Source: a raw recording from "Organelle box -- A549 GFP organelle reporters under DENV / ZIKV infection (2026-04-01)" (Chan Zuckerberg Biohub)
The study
Live A549 human lung adenocarcinoma cells, each well carrying one GFP-tagged organelle marker (SEC61B, TOMM20, EEA1 or CLTA), were imaged in 3D on a spinning-disk confocal while uninfected or infected with dengue or Zika virus, in replicate wells.

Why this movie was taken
It is one field of a systematic collection made to record organelles over time with and without virus; it was not chosen for what it shows. This is dengue well D3; for this marker there are 18 dengue, 17 Zika and 17 uninfected fields. Left panel: GFP-CLTA, a marker for clathrin-coated vesicles, as a maximum projection that may not span the whole cell depth, shown with gamma 0.7; the brightest parts can saturate. Right panel: label-free phase, one plane, same field. No channel reports which cells are infected, and no nuclear or membrane stain is shown. Four frames, at 0, 6, 12 and 18 h after the first; filming began a few hours after virus was added (exact delay and dose not given). Cells can move, divide or detach unseen between frames. Scale 0.352 µm per pixel. No correction for bleaching, drift or focus was added.

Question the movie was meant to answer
Do the distribution and brightness of the clathrin marker, and the shape and number of the cells, change over 18 h in a dengue-exposed well, and does any change differ from that in uninfected wells?

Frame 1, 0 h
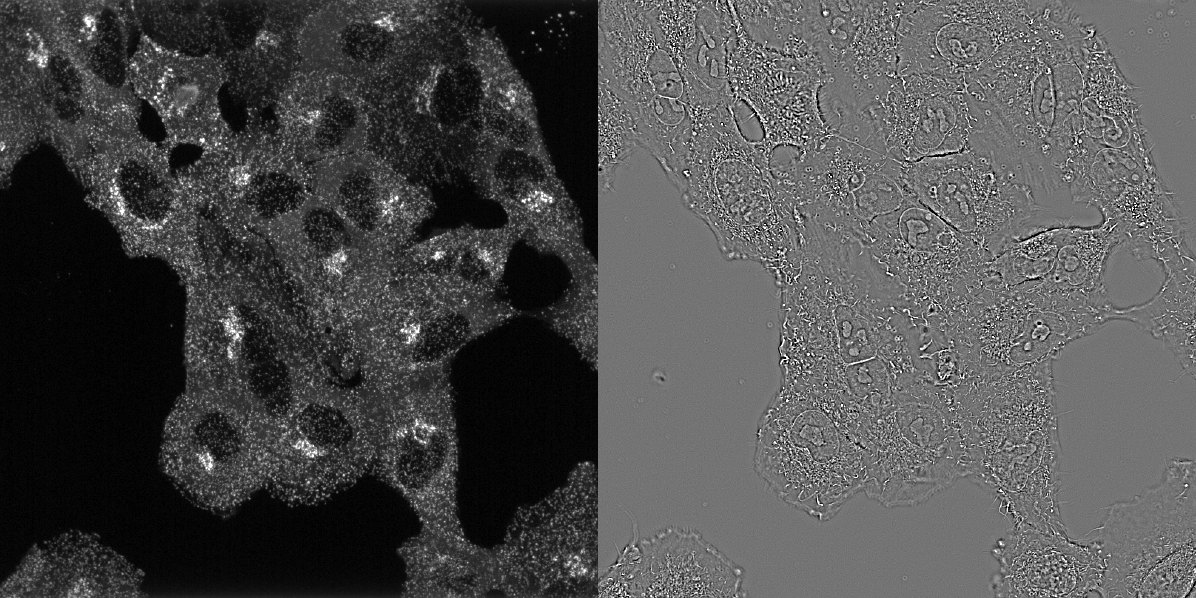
These A549 lung epithelial cells sort membrane cargo with clathrin, a lattice of heavy and light chains that bends membrane into coated pits and vesicles. GFP-CLTA, the tagged light chain, reports assembled coats as spots and unassembled or unresolved protein as haze. In other work, coats at the plasma membrane form and uncoat within about a minute or two, while clathrin at the trans-Golgi network and endosomes carries cargo between internal compartments. Dengue typically enters through clathrin-mediated endocytosis (PMC2592694), then replicates on ER membranes and leaves through the Golgi. Frames six hours apart cannot follow single vesicles, so the experiment probes slower changes in clathrin organisation and cell health.

At present most cells keep an ordinary two-part arrangement: fine puncta spread to their margins, with a dense cluster beside the nucleus, probably trans-Golgi and recycling-endosome clathrin. Nuclei exclude the haze; puncta over them probably lie on membrane above or below, collapsed by projection. The cells form a flat, spread island with open gaps, and phase shows nuclei with nucleoli in most.

One cell beside the small gaps near the top is probably in mitosis. It has drawn its edges in, shows no nucleus or nucleolus, and holds coarse CLTA spots around a smooth, fan-shaped bright zone about 9 µm long. CLTA concentrates on the mitotic spindle in other human cells (PMC2994903), so this zone is probably the spindle. Nothing here identifies infected cells, and virus was already present, so this is not an uninfected baseline.

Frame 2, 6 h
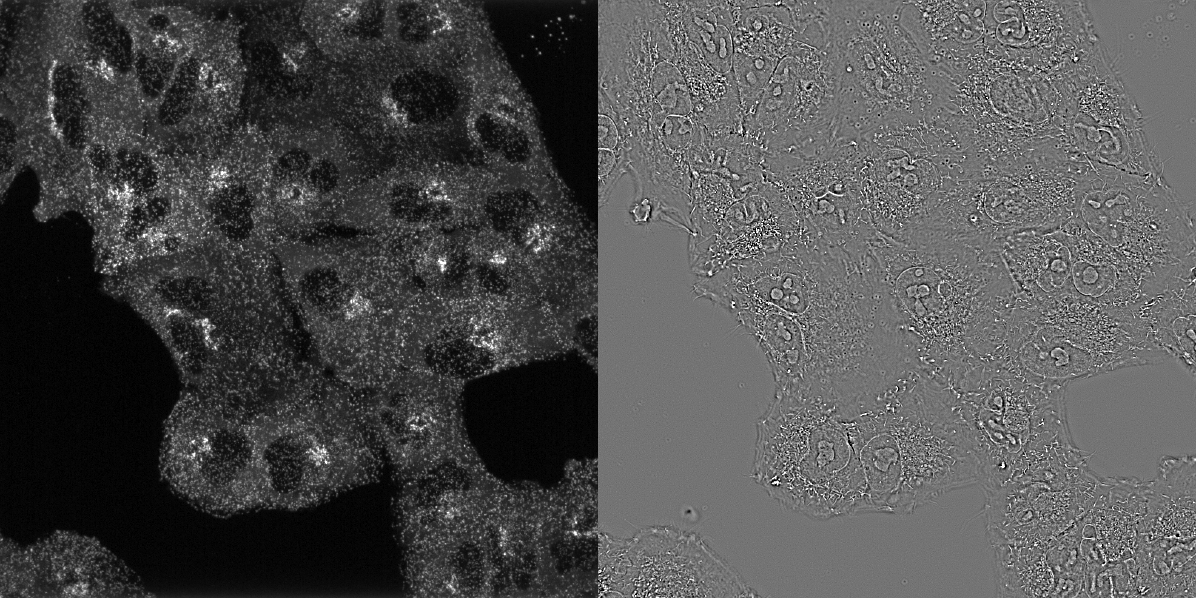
The island is closing up while its cells keep their clathrin organised. The small openings near the top and the two in the right half have filled. The narrow cell bridge to the lower-right group has broadened, and the bay beside it has shrunk by half, from about 3,500 to 1,700 µm². The free left margin has also moved about 10 µm outward. Epithelial cells usually close such gaps by pushing out lamellipodia and making new contacts, probably the case here; narrow slits still separate some neighbours.

Division has probably added cells too. Where the likely mitotic cell lay at 0 h, two cells now meet along a straight border, each with its own nucleus and CLTA cluster, as daughters would. The other nuclei crowding the upper left and lower right could come from division or from migration into view.

Puncta still reach the cell margins, and nearly every cell keeps a cluster beside its nucleus. One beside the hole has loosened from a compact patch into a broader mesh, perhaps Golgi reorganisation or a change of cell shape. The brightest clusters are about 15% dimmer, which bleaching or flattening could explain. A few cells already exclude CLTA from several rounded lobes grouped around a cluster, probably lobed nuclei. There is no widespread rounding, so no clear toxicity yet; infection itself remains untested.

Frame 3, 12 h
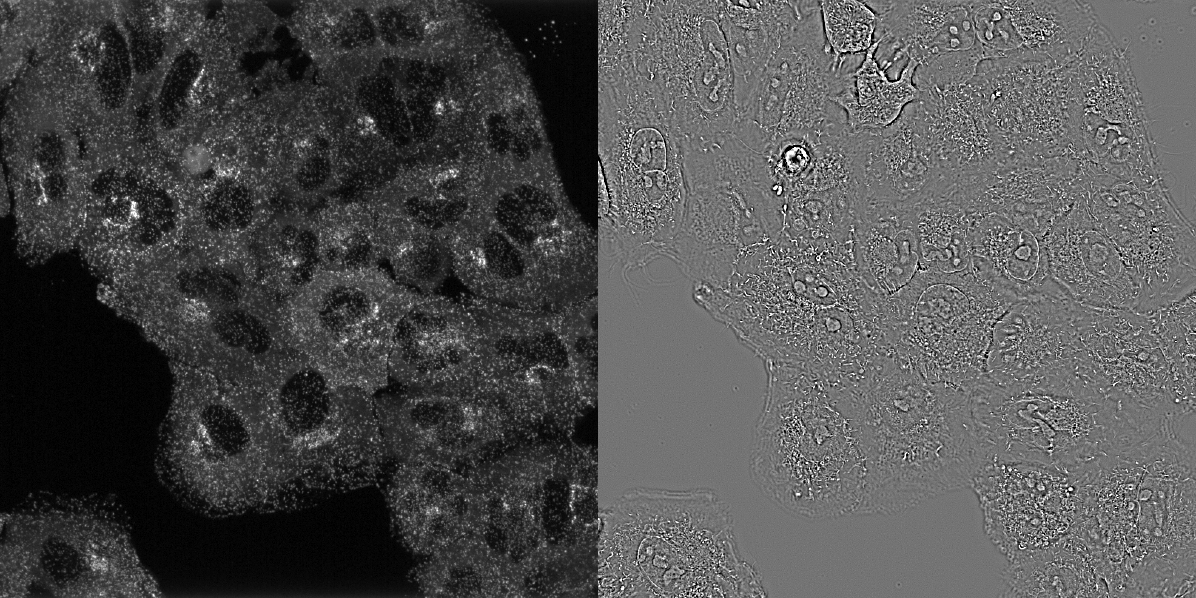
The epithelial sheet has sealed the large hole on its right: cells now cover a gap roughly 40 µm across, leaving only a remnant at the field edge and small slits at cell junctions. The upper part of the left margin has also moved about 10 µm into open space. This probably combines lamellipodial crawling with inward cell movement and some division. Such coordinated spreading argues against general loss of motility or adhesion.

Near the top, however, two cells have pulled in into angular, high-contrast shapes joined by a narrow bridge, and gaps in the clathrin layer have opened around them. Neither shows a nuclear outline, nucleoli or a CLTA cluster. They could be a pair finishing division, since mitotic A549 cells in uninfected fields of this experiment also turn angular while staying attached, or two cells retracting under stress. Below them lies a refractile round body about 9 µm wide, whose CLTA signal is diffuse haze without clear puncta, with smaller bright fragments beside it. It is small for a mitotic A549 cell, so it is probably a dying cell or fragment. Infection or ordinary turnover could explain it.

Elsewhere puncta still reach the margins. Several nuclei are horseshoe-shaped or lobed around a CLTA cluster. The brightest clusters are about 30% dimmer than at 0 h and often looser, though some remain compact; bleaching could explain part of the dimming, while looser clusters may reflect Golgi rearrangement as cells move.

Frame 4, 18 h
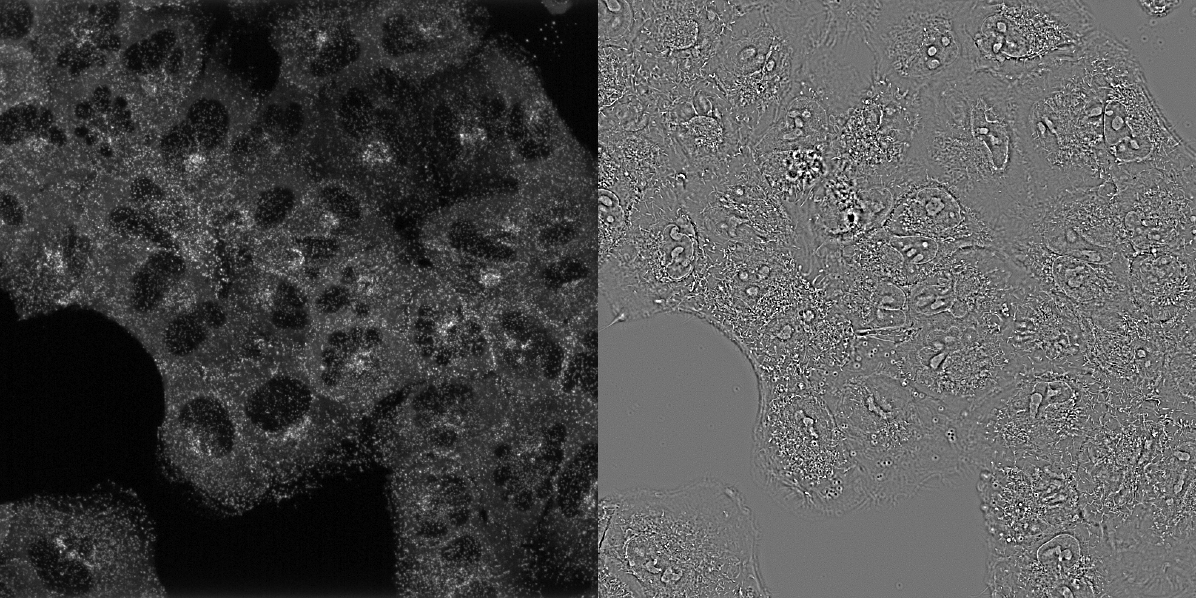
The epithelial sheet keeps spreading, and more of its cells now have misshapen nuclei. On the upper left, cells have advanced roughly 15 µm into open space, while the margin below has barely moved. The smooth concave edge already present there now extends along the whole left bay, perhaps because actin shares tension along it. Cells have also advanced at the upper right.

The angular cells near the top are no longer recognisable. Their former site is now a patch of about 600 µm² almost without CLTA, with only faint fibres in phase, so it is either bare or covered by a very thin cell edge. Two granular, high-contrast masses lie below it, one where the round body was. These could be dying cells or remnants taken up by neighbours, but respreading or movement of the angular pair cannot be excluded.

Several cells exclude CLTA from clusters of small round areas rather than one oval, often around central puncta. These are probably lobed or fragmented nuclei, perhaps after faulty mitosis, because phase shows nucleoli inside some lobes. Uninfected fields of this experiment contain similar nuclei at 18 h, so the shape alone does not point to dengue.

Peripheral puncta persist, though about a quarter weaker than at 0 h, while the brightest perinuclear clusters have lost about 40% and are mostly more diffuse. In three uninfected fields the same clusters lost only about 15-25%, so bleaching common to all wells probably does not explain the whole drop.

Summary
A549 cells use clathrin coats for uptake at the plasma membrane and for sorting at the trans-Golgi network and endosomes. Six-hour spacing shows only where GFP-CLTA resides, not vesicle traffic. At 0 h the cells formed a gapped island, with fine puncta reaching their margins and bright perinuclear clusters, probably trans-Golgi and recycling endosomes. One angular cell without a nucleus held a spindle-like CLTA zone, and by 6 h two daughter-like cells lay in its place, a probable division. The cells closed many small openings by 6 h, nearly sealed the large right-hand hole by 12 h, and advanced on the left throughout. This probably combined crawling, new junctions and division. Near the top, two bridged angular cells and a small refractile body appeared at 12 h; by 18 h the angular cells were gone and granular masses lay nearby, suggesting limited death, although the angular pair may have been dividing. Perinuclear clusters became dimmer and looser, while peripheral puncta persisted with a smaller loss. Lobed CLTA-free areas, probably nuclei, were visible in a few cells at 6 h and in several by 12 and 18 h.

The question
Partly. Clathrin organisation shifts between 0 and 18 h: the brightest perinuclear clusters lose about 40% of their intensity, while puncta away from them lose about a quarter and remain spread through the cells. Cells rise from about 62% to 77% of the field by CLTA signal, and more nuclei appear; division probably contributes, but migration into view cannot be separated. Shape changes are local, with no widespread rounding or detachment. Compared with three uninfected fields from two wells, spreading, angular cells and lobed nuclei are not specific to this field. Cluster dimming is stronger here and in two other dengue fields (about 30-40%) than in the uninfected ones (about 15-25%), while peripheral puncta fade similarly (about 20-25% against 18-21%). This suggests a selective loss in dengue wells, but few wells were compared and infected cells are unidentified, so the cause remains untested.

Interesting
1. Multilobed CLTA-free areas, some around central puncta, are probably lobed or fragmented nuclei after faulty mitosis, with Golgi clathrin gathered near the centrosome. One of the daughter-like cells at 6 h has a small extra CLTA-free area, as a missegregated nucleus might. Confidence is moderate to high that they are nuclei, since phase shows nucleoli in some lobes, but low that dengue causes them, since uninfected fields have them too. DNA, lamin and centrosome labels with imaging every few minutes would test this, scored in infected and uninfected wells.

2. Perinuclear clathrin fades more than peripheral puncta, and more in the dengue fields than in the uninfected ones. That could mean Golgi dispersal, reported late in dengue infection elsewhere (PMC8648732), or reduced recruitment of adaptors such as AP-1. Confidence is moderate in the difference and low in the cause: saturation at 0 h, projection and field-to-field variation remain. Full-depth linear intensities over all fields and TGN46 and AP-1 staining alongside dengue antigen would help.

3. Clathrin seems to leave its perinuclear cluster for the spindle in dividing cells: the likely mitotic cell at 0 h has coarse scattered spots around a smooth CLTA zone, and an uninfected cell shows two such zones flanking a dark, plate-like gap. CLTA is known on spindles (PMC2994903). Confidence is moderate without a DNA or tubulin label. Imaging every few minutes with both would show whether spindle clathrin is normal in infected cells and whether errors there produce the lobed nuclei.

